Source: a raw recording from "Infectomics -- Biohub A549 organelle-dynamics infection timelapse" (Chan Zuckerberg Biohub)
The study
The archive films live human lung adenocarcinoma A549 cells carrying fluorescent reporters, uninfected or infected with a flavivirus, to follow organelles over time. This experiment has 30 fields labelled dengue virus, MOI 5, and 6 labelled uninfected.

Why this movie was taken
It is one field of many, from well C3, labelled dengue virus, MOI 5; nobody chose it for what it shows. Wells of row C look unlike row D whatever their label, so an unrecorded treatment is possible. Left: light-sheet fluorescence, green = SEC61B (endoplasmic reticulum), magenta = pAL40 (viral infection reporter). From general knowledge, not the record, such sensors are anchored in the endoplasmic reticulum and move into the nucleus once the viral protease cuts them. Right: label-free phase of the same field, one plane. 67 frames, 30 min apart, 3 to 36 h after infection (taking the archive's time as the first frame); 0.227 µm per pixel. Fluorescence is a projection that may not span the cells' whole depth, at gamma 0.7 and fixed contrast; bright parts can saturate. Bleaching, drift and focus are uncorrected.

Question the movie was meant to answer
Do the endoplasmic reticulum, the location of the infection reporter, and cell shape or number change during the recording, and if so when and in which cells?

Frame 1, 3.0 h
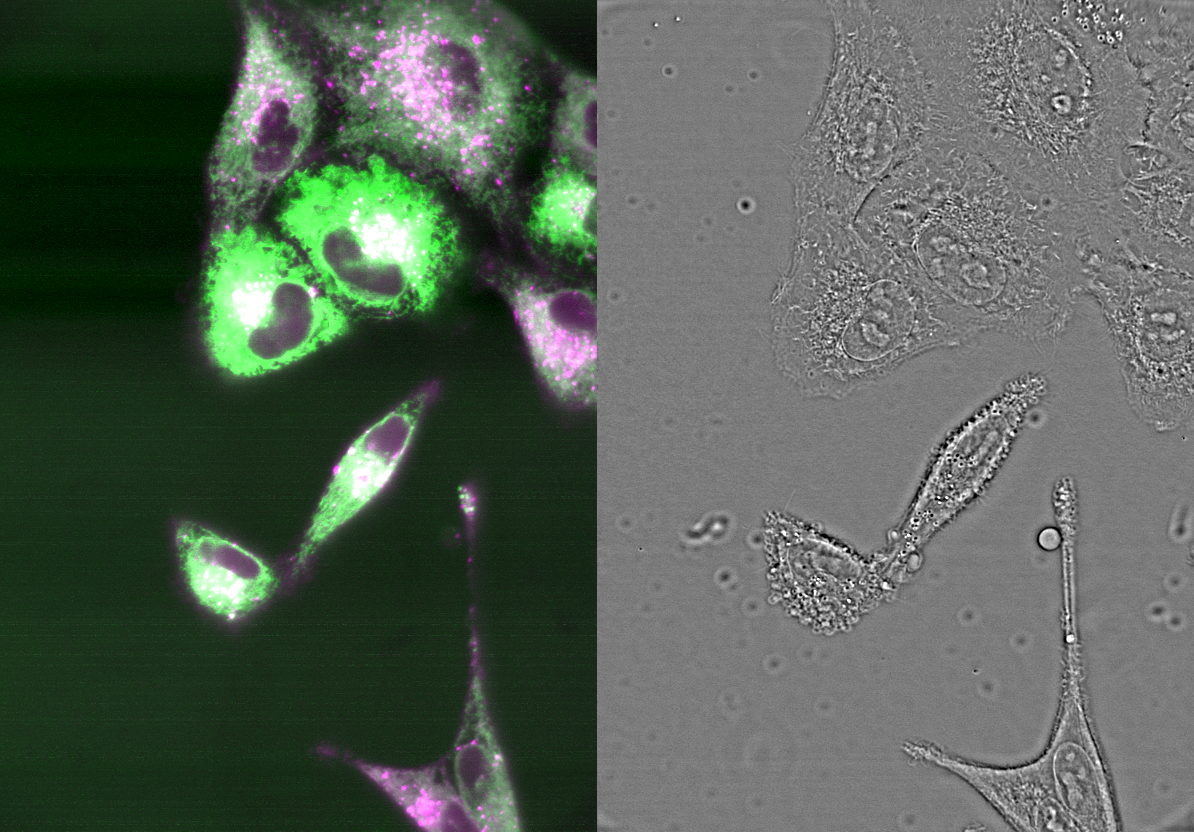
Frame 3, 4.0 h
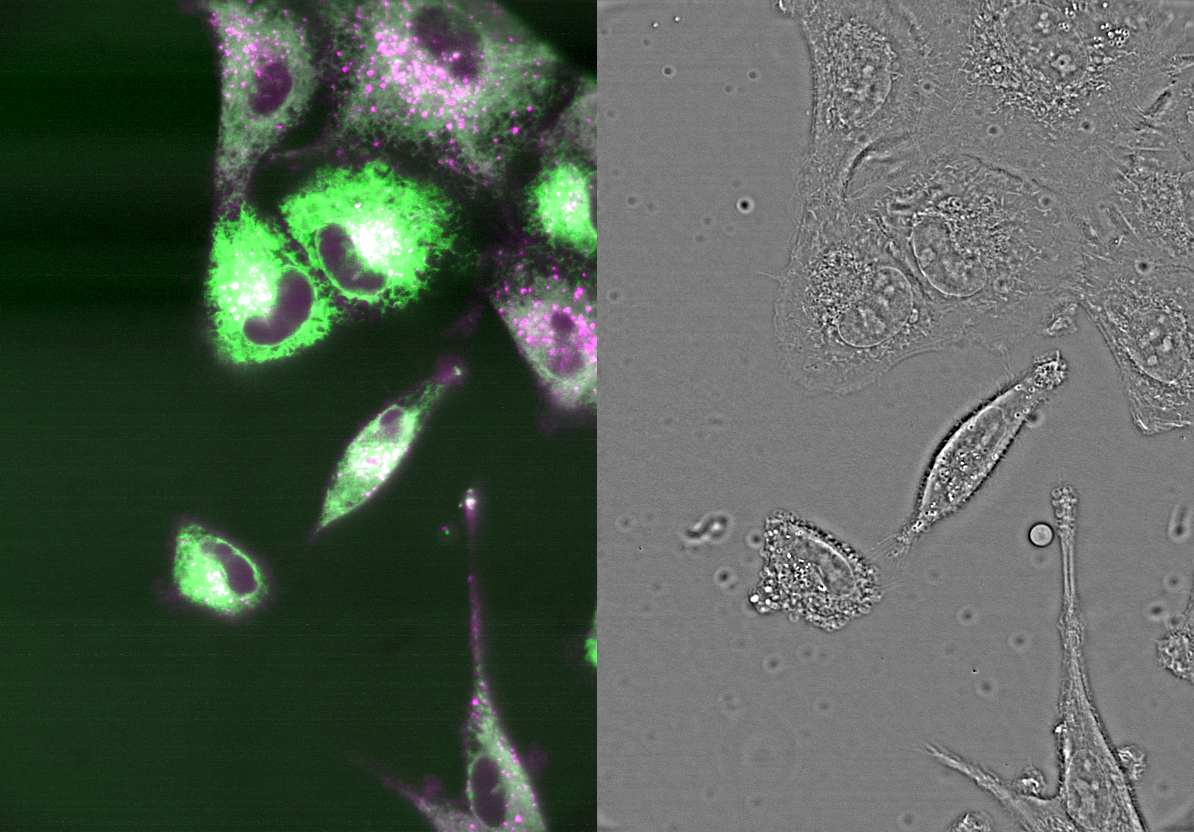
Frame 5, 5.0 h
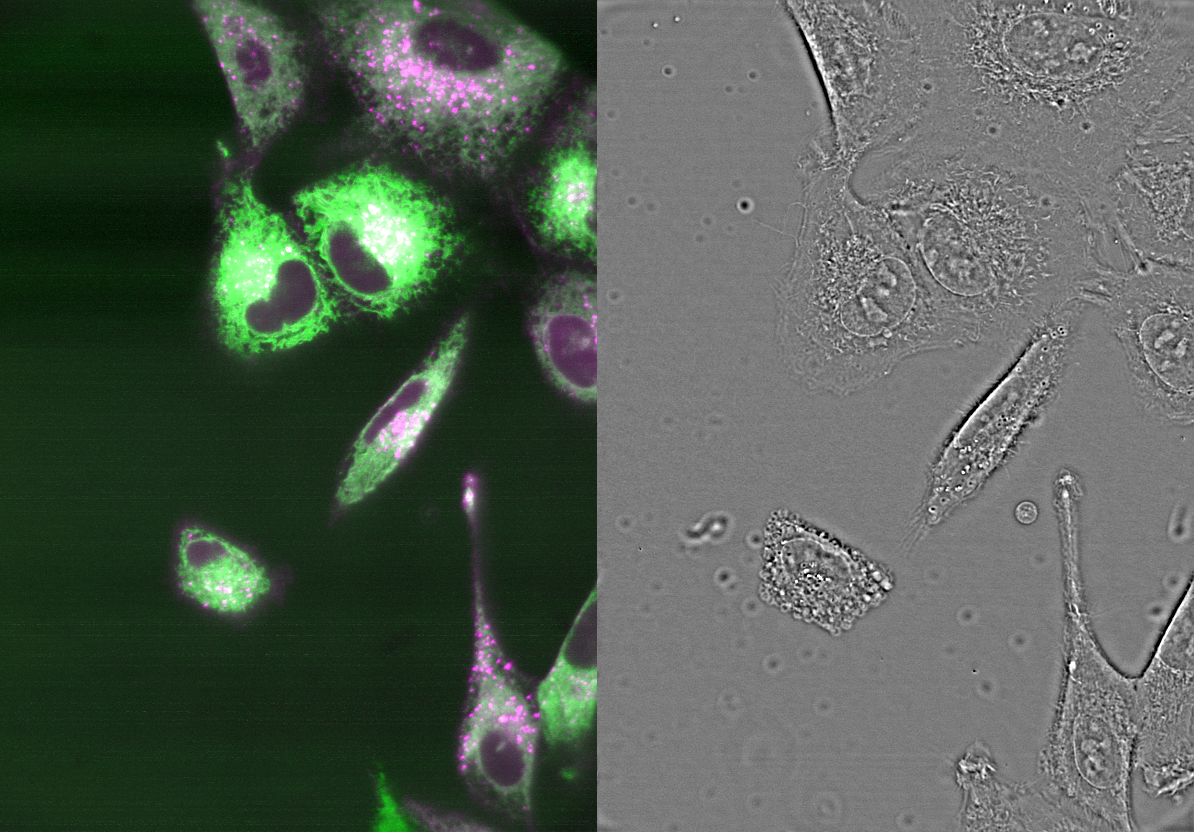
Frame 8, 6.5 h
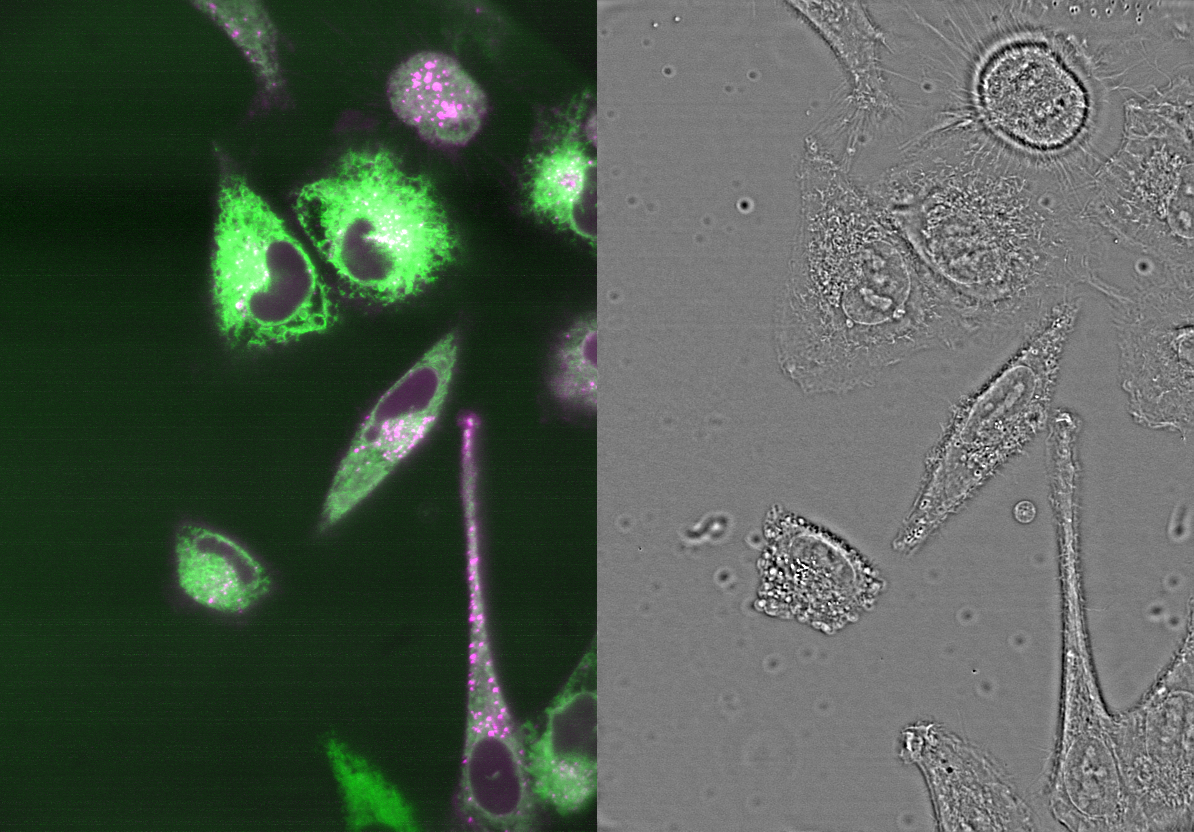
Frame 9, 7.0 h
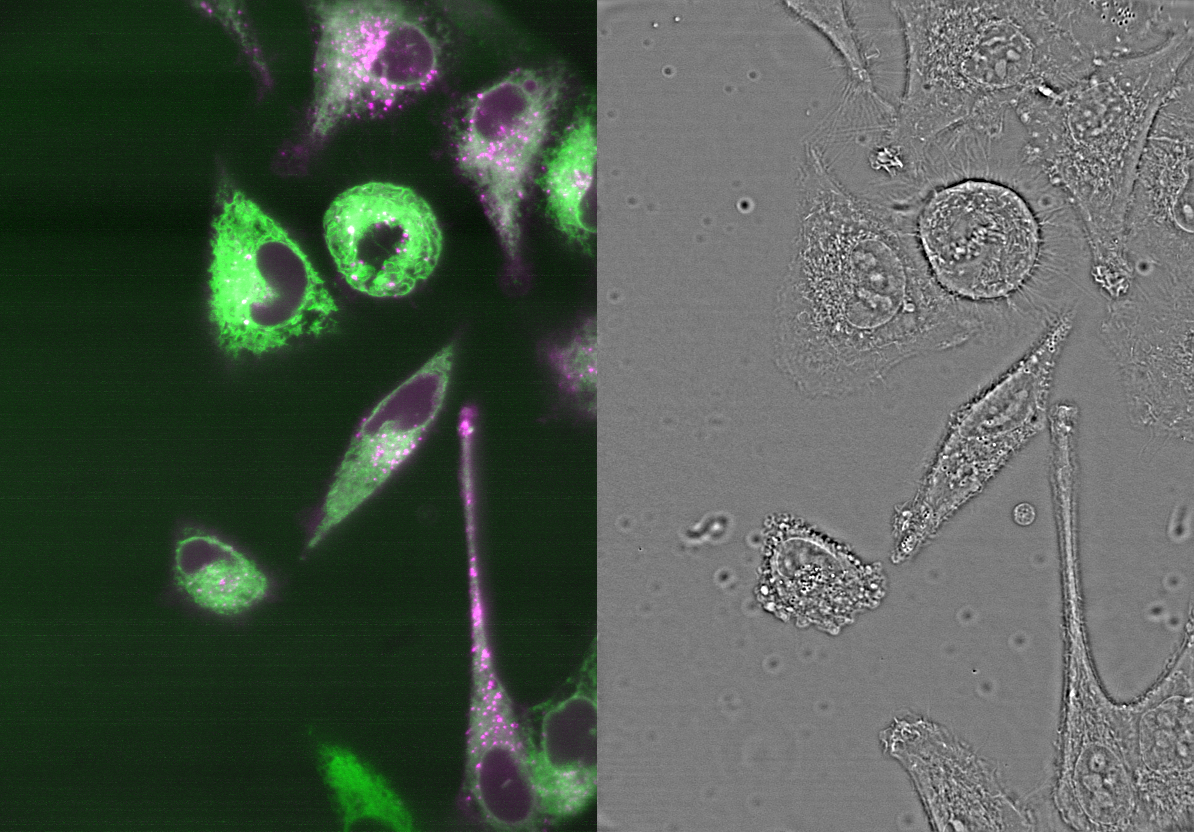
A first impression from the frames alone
No nucleus accumulates the protease reporter through 36 h in a field labelled dengue, MOI 5. Seen: every intact nucleus stays no brighter in pAL40 than its cytoplasm, including in cells born during the movie. Established: at a true MOI of 5 with random infection, fewer than 1% of cells should escape. Notes: pAL40 fills most nuclei by 17.5 h in a row D field at the same contrast. Inference: infection or polyprotein processing in this well is absent, blocked or very weak, so the label may not describe its state. An unrecorded antiviral treatment, failed inoculation or plate-map error would each fit.

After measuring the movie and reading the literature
A dengue-labelled well shows no sign of infection
In one field labelled as heavily dosed with dengue virus, none of 167 nucleus measurements over 33 hours shows the infection sensor collecting in the nucleus, while in two other dengue-labelled wells it fills most measured nuclei by 17 to 22 hours, so the label may not describe what happened in this well.

The infection sensor is held on the endoplasmic reticulum until viral protease frees it, after which it collects in the nucleus (general knowledge; same design in PMC9640912). In this field, labelled dengue MOI 5, 0 of 167 nucleus measurements show that. Why is untested: there is no antigen, RNA, plate map or treatment record.

I found nuclei as holes in SEC61B, without using the sensor channel, and compared sensor brightness inside and around each hole in every third frame. In C3 the median ratio stayed near 0.4-0.6 and never exceeded 0.95. The same code finds accumulation where it is plain by eye: in D3 and D4 nuclei begin to fill at 6.5-10.5 h, and at 17-22.5 h 69 of 74 and 46 of 52 exceed the cytoplasm. Bleaching cannot explain C3, since nuclear signal more than doubled in D3 and D4 while it fell in C3 with the cytoplasm. Projection can lay ER over a nucleus, as in the daughters of one late division, but there SEC61B brightens too. The movies are gamma-compressed projections; since D3 and D4 come in the same format, it is unlikely that this hid filled nuclei in C3.

The observation stands for measured nuclei, and so does the 17.5 h comparison. C3 behaves like uninfected C2 (0/201), like C4 (0/307), and nearly like the doubtful D2 (2/405). Of six wells examined, one field each, only D3 and D4 look infected. Similar published reporters switch on at about 8-12 h in U2OS cells at MOI 10, so silence to 36 h is unlikely to be a slow start. Random escape at MOI 5 is 0.67% per cell; some D4 cells do escape, but that would not empty two wells.

The cause stays open. An unrecorded treatment of row C that blocks infection is my first choice (about 45%), virus never added to row C and D2 the second (about 35%). The evidence for a treatment is mixed: row C nuclei barely increase while D2 goes from 10 to 25, but D3 ends at 13 from 12, C3 cells still divide, and phase cover rises in row C too. A blind or different reporter (about 10%) is possible, because SEC61B contrast did not distinguish even the clearly infected wells.

The record already warns about row C and D2 but gives no reporter result. The value is quality control: C3 and C4 should not be used as infected samples without antigen or RNA staining and the plate map. It is not new biology.

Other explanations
1. Virus was never added to row C or D2 (plate-map error or another design), about 35%. For: C3, C4, C2 and D2 are alike in reporter location. Against: does not itself explain the different look of row C, which may have a separate cause such as seeding.
2. Failed or inactive inoculation of C3 and C4 only, about 7%. Against: two wells failing while D3 and D4 work needs a shared cause.
3. Blind sensor, about 10%: row C cells carry another or non-cleavable reporter, or a protease inhibitor hides early infection. For: row C looks different. Against: the same two-colour pattern at 3 h. Untested: SEC61B local contrast did not separate clearly infected D3 and D4 from C2, so it cannot show whether C3 is infected.
4. Artefact of bleaching, focus, saturation or projection, under 2%. Against: nuclear signal rises in D3 and D4 in the same format; C3 nuclei appear as dark holes with rims.
5. Chance escape or slow infection at a true MOI 5, under 2%. Poisson escape is e^-5 = 0.67% per cell (established, random infection). Against the strict figure: D4 contains a few persistent non-responders, so real escape is higher there; but it would have to cover every measured cell of C3 and C4.

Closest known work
Nearest, PMC9640912 (passages opened): FlavER, an ER-anchored NLS reporter released by NS2B3. Same principle. In U2OS at MOI 10 nuclear signal begins about 8 h and keeps rising; with catalytically dead protease (S135A) it does not translocate. D3 and D4 match its positive timing; C3 matches its negative state. Differs: construct, cell line, no silent infected-labelled well in the passages read.
PMC12336820 (passages opened): reporters of this kind in U2OS at MOI 10, onset about 8 or 12 h and completion about 16 or 24 h depending on cleavage site. C3 is silent to 36 h, beyond these delays. Differs: construct, cells.
PMC5826272 (passages opened): dengue in Huh7 at MOI 1 and 10; viral RNA varies widely between cells and the infected fraction rises with time and MOI. Bears on escape, not on a wholly negative well.
PMC5697845 (abstract only): DENV protease sensor with nuclear Cre in BHK-21.
PMC6117097 (abstract only): niclosamide retards dengue in A549, so a drug can block infection in this line; no link to this plate.
Left as new: only the quality-control fact about these archive wells.

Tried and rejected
Red-dominant blob counts did not support the contrast: 9-17 per frame in C3, 17.7-25.2 in D3, but 15.7-23.8 in the negative D2, probably because reporter expression differs between cells. Whole-field pAL40/SEC61B correlation agrees in direction (C3 0.62-0.74; D3 0.84 to about 0; D4 0.63 to 0.04-0.19), but D2 is lower than C3 at 0.51-0.59 with no nuclear signal, so it mixes in expression differences. SEC61B local contrast as a reporter-independent sign: no separation. Phase cover is threshold-dependent and falls in the crowded D2 field; fluorescence cover falls in row C (C3 0.65 to 0.50) but is also flat in D4 (0.60 to 0.58), so neither cleanly shows a row effect. Detected nuclei undercount cells. Checks returned no output and left no result files; replaced by a check.

